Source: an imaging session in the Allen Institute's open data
# A few degrees of gaze change which cells fire in primary visual cortex

A head-fixed mouse watched the same eight photographs flash for an hour. In layer 2/3 of her primary visual cortex, the typical picture-selective neuron answered its favourite photograph on only 4% of flashes. That looks like a very unreliable cell. But the answers came in streaks, and a streak seldom survived a jump of the eye. A shift of a few degrees handed the same photograph to a partly different set of neurons. It recruited more of them than swapping the photograph did, and the direction in which the mouse usually looked was the one that drove the fewest.

Two other things stand out. A third of the selective cells fired after the picture had gone. And a short film woke neurons that had been nearly silent for the whole hour.

## The circuit and the experiment

Layer 2/3 excitatory neurons combine input from layer 4 with local excitation, inhibition and feedback, and send the result to higher visual areas. Each looks at a patch of the retina. Here 85 of them, 175 µm deep, were imaged 31 times a second with the calcium indicator GCaMP6f in a six-month-old female.

She had been trained to lick when a repeating picture changed. This session was passive, with no rewards, and used a second set of pictures that she had met in three earlier sessions. Each flash lasted 250 ms and was followed by 500 ms of grey. There were 4,595 flashes, including 355 changes of picture, and 203 further flashes were left out. Five minutes of grey came before and after, and then ten showings of a 30-second film. She ran for 65% of the picture hour.

A cell "fires" or "answers" here when it makes a calcium transient at least five times its noise. These are probably bursts, and single spikes will mostly be missed. Screen light leaked into the microscope, which confirmed the stimulus timing. It was subtracted along with the neuropil, the glow of surrounding axons and dendrites. Gaze was observed, not controlled, and its angles are approximate because they rest on an assumed eye size. Ranges in brackets are 95% intervals.

Activity was very sparse. The median cell fired once every two minutes, and an average flash activated 1.1 of the 85 cells. Fifty-seven cells (67%) were selective among the pictures. Four busy cells answered 35–83% of their favourite's flashes and made 36% of all transients. The pattern on a single held-out flash identified the picture 57% of the time, or about a third of the time without those four, against 12.5% by chance.

## Most selective cells prefer a gaze as well as a picture

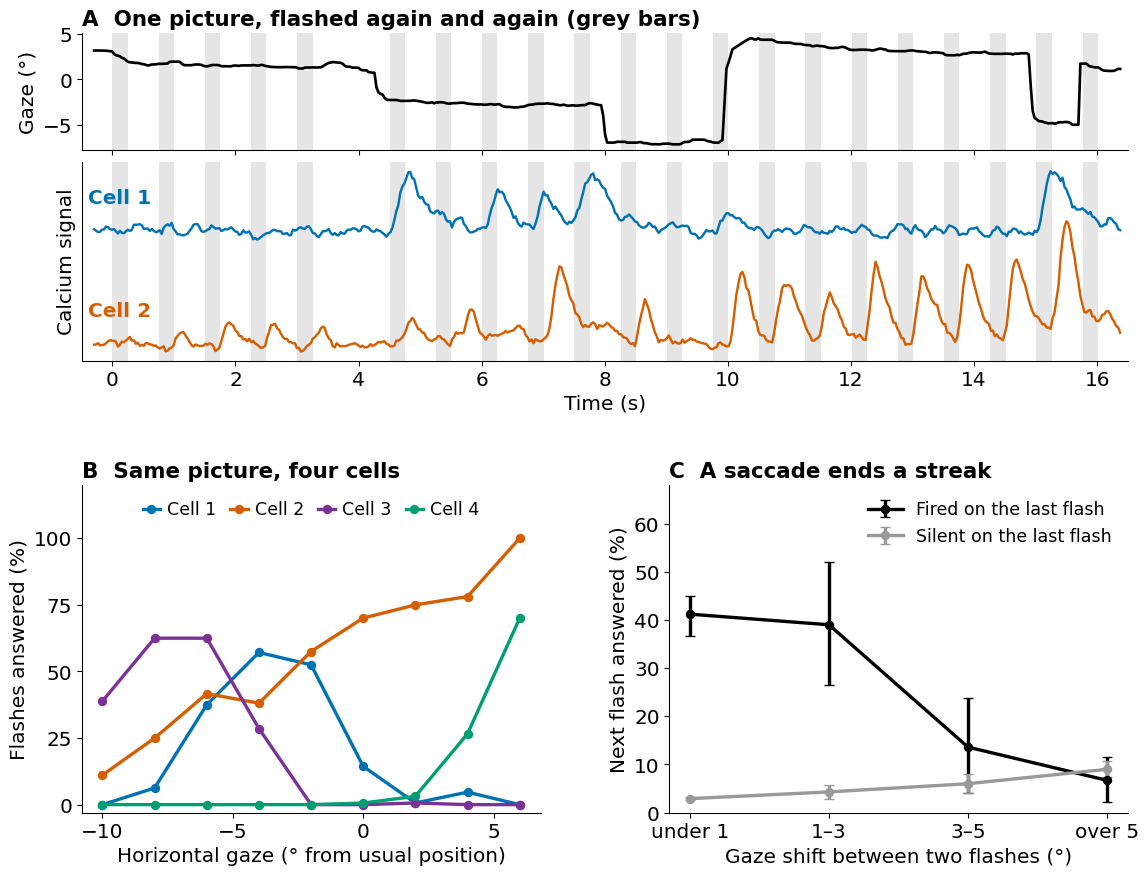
The eye made about seven saccades (quick jumps) a minute, with a median horizontal size of 6°. On nine flashes in ten it lay within a range only 12° wide. That range was enough to turn cells on and off. Cell 1 in the figure, one of the clearest, answered more than half the flashes of its picture when gaze was 1–5° to one side of the usual position, and 1% when it was 1–3° to the other side. Other cells answered the same picture at other positions (panel B).

Horizontal gaze predicted held-out responses better than chance in 50 of the 57 selective cells. Running did so in 28 and pupil size in 9. Within 1° of a cell's best gaze, found from separate trials, the chance of a response averaged 26%. More than 4° away it was 6%. Only four cells answered over a quarter of their favourite's flashes overall, but 19 did at their best gaze. Even there, the median cell missed more than four flashes in five.

The eye tended to sit further to one side when the mouse rested, so gaze could have been standing in for her state. Yet it still added to the prediction in 43 cells after allowing for running, pupil size, brain motion and time in the session. It also predicted responses equally well within running periods alone. It is far from a complete account, however. Gaze explained a median 6% of the flash-to-flash variance in these noisy signals, although it explained 25–53% in eight cells.

The probable mechanism is simple. A saccade slides the photograph across the receptive field, and a cell with a high threshold bursts only when the right feature lands in the right place. If so, the best gaze should depend on the picture. It did in 5 of the 12 cells that answered two pictures often enough to compare. In the other seven no difference could be shown, so a direct eye-position signal may contribute too.

Gaze also made cells look coupled. Pairs that liked the same picture at a similar gaze fluctuated together, with a mean correlation of 0.10, whereas pairs with distant best gazes did not (−0.02). Allowing for gaze halved the first figure.

## A saccade ends a streak and recruits new cells

Leaving aside the four busiest, a selective cell that had just answered its picture answered the next flash 41% of the time if the eye stayed put. If it had just been silent, the chance was 3%. Streaks even bridged an omitted flash, resuming 35% of the time. After a gaze shift of more than 5°, this apparent memory vanished: cells that had just fired answered 7% of the time, and cells that had been silent 9% (panel C above). The four busiest were more tolerant, and carried on through such a shift 70% of the time.

The eye holds only part of what carries over from one flash to the next. Fixed gaze preferences predict that a cell would answer again about 18% of the time, half the observed figure or less. And of the streaks that stopped while the picture was still repeating, seven in ten did so with the eye still. Slow changes of excitability probably matter as well.

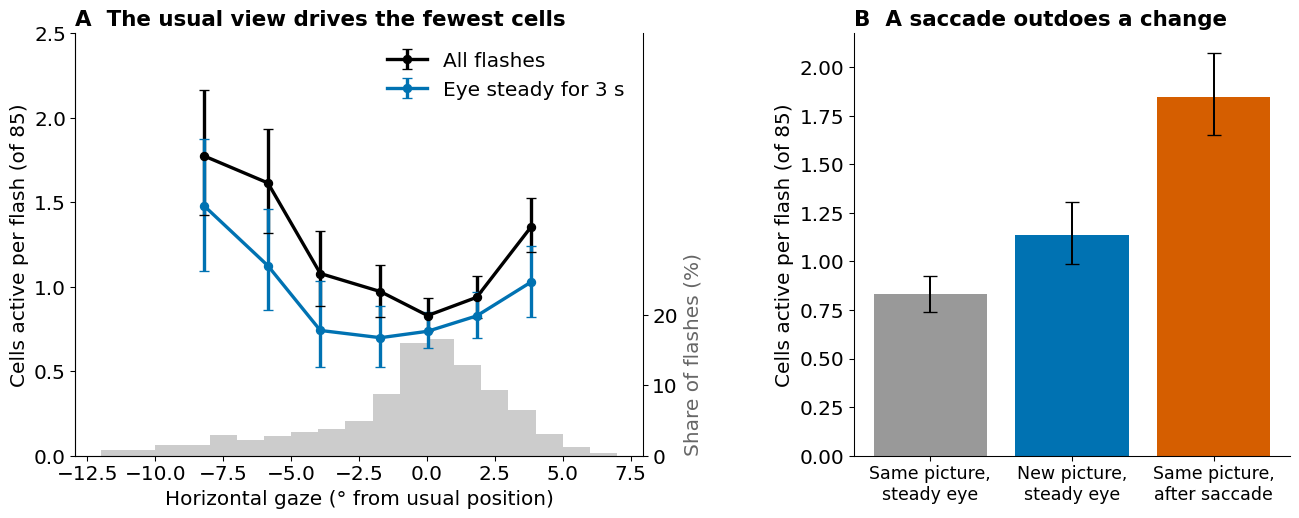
Saccades raised total activity too (panel B). With a steady eye, a repeated picture activated 0.83 cells and a new picture 1.14. The same old picture just after a gaze shift of more than 3° activated 1.84, or 2.2 times as many as a steady repeat (1.9–2.5). The doubling held when the saccade fell in the grey gap between flashes, and when it brought the eye back near its usual position. Saccades tended to come as the mouse briefly slowed her running, but the doubling held at rest too. The neuropil response grew about 2.2 times after a saccade and 1.7 times after a change, though part of the saccade's rise began before the flash.

A shifted picture falls on fresh, unadapted inputs, which probably explains much of this. But saccades also had an effect with no picture present. On the grey screen, the half second after 71 saccades held 35 transients where about 12 were expected. That could be a motor signal, or the screen's edge moving across the retina. Other work finds saccade responses in about 9% of mouse visual cortical neurons (King et al., 2023, eNeuro). Either way, the amount of activity in this patch cannot by itself tell a changed world from a moved eye.

## The usual view is the quietest

If a photograph is just a collection of features, no viewing angle should be consistently worse than the angles on both sides of it. Here one was (panel A above). With gaze within 1.5° of its usual position, a flash activated 0.85 cells. More than 3° away it activated 1.46, or 1.7 times as many (1.5–2.0).

The rise appeared on both sides, for all eight pictures, and in 63 of the 85 cells. It was present during running (1.8 times) and rest (1.6 times). Recent saccades account for only part of it, since the ratio was still 1.5 (1.2–1.9) after the eye had been steady for three seconds, although the trough was then broader. It also survived allowing for pupil size and time. The neuropil showed a weaker version, at 1.2–1.4 times.

Much depended on where the eye had lately been. At an off-centre position that it had occupied for under 10% of the previous two minutes, a flash activated 1.86 cells. At one it had occupied for over 30%, the figure was 0.98, close to that for the usual view. This 1.9-fold difference (1.6–2.4) held with a steady eye. After allowing for position itself, time spent there in the previous two minutes still predicted activity, whereas time spent there in the next two did not. That may be why the off-centre advantage shrank from 1.8 and 2.0 in the first two thirds of the hour to 1.3 in the last, when the eye spent much more time off to one side.

My guess is that the circuit adapts, over seconds to minutes, to the views it has been receiving. The usual view would then be quietest because it is nearly always well used. The effect need not be specific to one picture, since time spent at a position under other pictures also counted. Longer memory could add to it: familiar pictures are known to drive fewer layer 2/3 excitatory cells than novel ones in this task (Garrett et al., 2020, eLife), and that familiarity might be tied to position on the retina.

One session cannot establish either account. An unusual eye position may mark a kind of alertness that the pupil misses. Activity during omitted flashes was also higher off centre, at 1.9 times, though with too few transients to judge (0.8–4.9). Adaptation predicts that the trough would form within minutes on the first day with new pictures, whereas familiarity built over days predicts that it would be missing.

## A third of the selective cells fire after the picture has gone

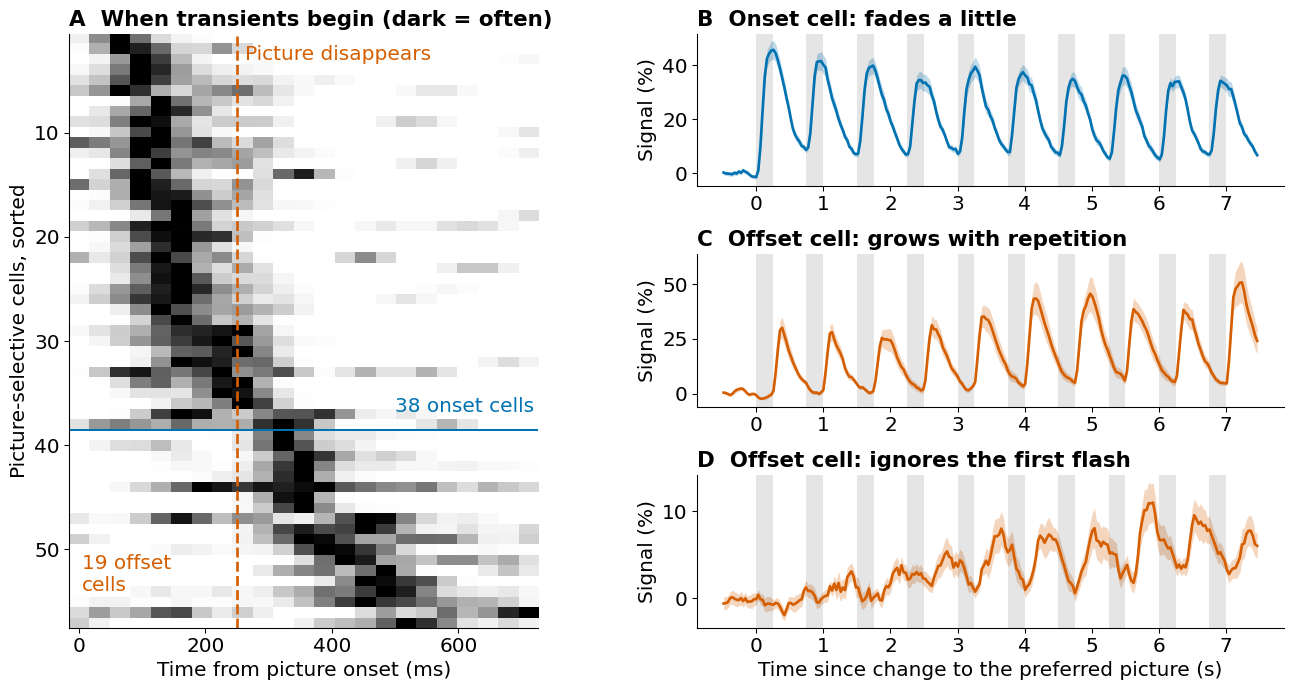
Thirty-eight selective cells began their transients during the flash or just as it ended, at a median of 160 ms. The other 19 began in the grey that followed, at a median of 420 ms, which is 170 ms after the picture vanished. The two groups meet without a clear gap, but timing was a stable trait: 49 of 52 testable cells fell in the same group in two independent halves of the trials.

These offset cells made 47% of all transients in the picture hour, and nearly half of that share came from two of the four busiest cells. Those two stayed quiet throughout the flash and rose sharply 70–100 ms after it ended. Offset cells were also about as informative as the onset group. Alone, they identified the picture on 35% of flashes, against 39% for twice as many onset cells (20% and 22% without the four busiest). The grey gap therefore holds a second, picture-specific volley.

For a receptive field, the removal of a dark patch is a brightening, so these cells may simply prefer the negative of some part of the picture. Rebound from picture-specific inhibition would look the same. Because every flash had the same length, a very delayed onset response cannot be excluded, though the sharp rise just after the offset argues against it for the strongest cells.

## Repetition weakens the onset volley more than the offset volley

The standard result in this task is strong adaptation, which has been modelled as synaptic depression (Hu et al., 2021, PLoS Computational Biology). The neuropil behaved that way. Its response to a change was 1.6 times that to a repeat, and the whole drop was over by the second flash. One omitted flash restored it only slightly, to about 1.2 times.

The number of bursting cells changed less. Over all gaze conditions, a change activated 1.18 times as many cells as a repeat (1.06–1.33). The excess lay in the onset volley (1.33 times), with none detectable in the offset volley (1.03). An omission gave the next flash no clear boost. The size of the change effect depends on the measure: the Allen Institute's own estimate of events, which probably discounts sustained activity, gives about 1.5, close to the neuropil. There too the onset volley gained most, at 2.0 times against 1.2.

Some offset cells grew with repetition. One answered 51% of first flashes and 71% of the sixth to tenth. Another answered just 1 of 44 first flashes, but 22% of the sixth to tenth (panels C and D above). Both increases survived allowing for gaze and running. These are the clearest cases, and one offset cell did the reverse, falling from 34% to 9%. A plausible explanation is that inhibition adapts along with excitation, so that some cells are gradually released.

When a flash was omitted, the population fell to 0.23 active cells. Only one cell clearly fired more often then than during flashes, and it did so on just 7 of the 203 omissions, all at rest. The modest change signal does not mean the mouse had stopped watching. When running, she slowed by about 8 cm/s after a change, against 1 cm/s after a repeat.

## Different cells lead during the film

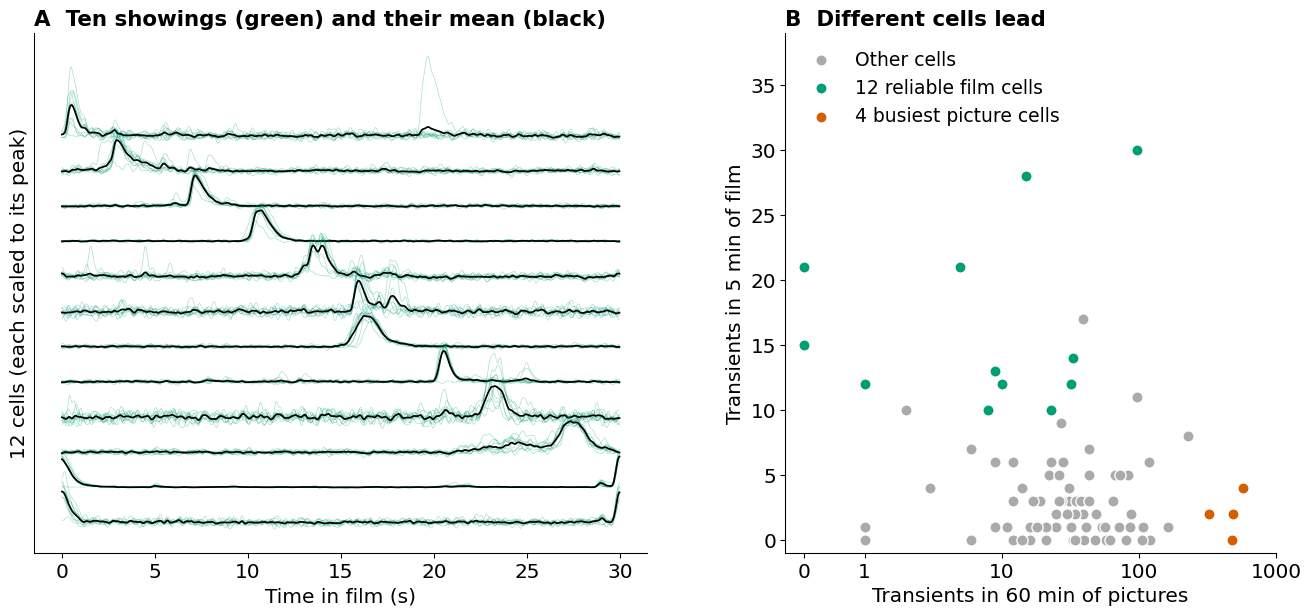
The film and the pictures drove the same mean rate, about one transient per cell per minute, but different neurons led. Twelve cells fired at a fixed moment of the film on at least eight of ten showings, where chance would give none. They made 48% of the film's transients and under 5% of those in the picture hour. Two had not fired once in 4,595 flashes. Running also followed the film, with a halt near the start of nine showings, but most of the twelve fired whether the mouse was running or still.

The four busiest picture cells did the opposite. They made 150 transients in the last five minutes of pictures and 8 in the five minutes of film. Yet there were not two separate populations. Five of the twelve film cells were also picture-selective, and selective cells as a whole made about half of the film's transients. Activity under one stimulus was a slightly negative guide to activity under the other (rank correlation −0.23), and no guide at all without the twelve (−0.05). Part of the negative trend may be selection, since a cell had to be active at some point to be found.

So near-silence under eight photographs does not mean that a neuron is weak or noisy. Given the right input, it can fire almost every time. The film cells managed this although gaze varied by about 2° between showings, on the roughly half of frames in which the eye could be tracked. They may need motion. A moving scene may also sweep the right feature across the receptive field wherever the eye points, whereas a still picture has to land on it.

## Bursts nearly stop on the first grey screen, but not on the last

In the opening five minutes of grey, while the mouse ran almost constantly, all 85 cells together made 30 transients. That is one-fourteenth of the rate under pictures, and 75 cells made none. In the closing grey period, when she mostly sat still, the rate was seven times higher, or half that under pictures, and 49 cells took part. Omitted flashes showed a similar contrast, with 0.14 active cells during running and 0.44 at rest, while real flashes gave 1.1 and 1.0. Running thus went with a quieter background and an intact visual response. Rest came mostly late, however, and even her 46 seconds of running on the closing grey gave five times the opening rate. Elapsed time, or an after-effect of the pictures, may matter as much as state.

Spontaneous activity bore little trace of the pictures. Cells that were more active under pictures tended to be more active on grey (rank correlation 0.39), but the four busiest made only six transients in ten minutes of it. After the picture hour, cells that shared a favourite picture were no more correlated than cells that did not (0.002 for both). With so few transients, weak replay could have been missed.

Seventeen cells were neither picture-selective nor even loosely locked to the film. Six of them still followed the rhythm of the flashes, which leaves 11 (13%) tied to nothing shown. One of the 17 was the most active cell in the closing grey period, with 39 transients in five minutes against 31 in the whole picture hour. It may be held down by visual stimulation. For the rest, the film cells and the narrow gaze windows suggest a simpler explanation: their feature may never have landed in the right place.

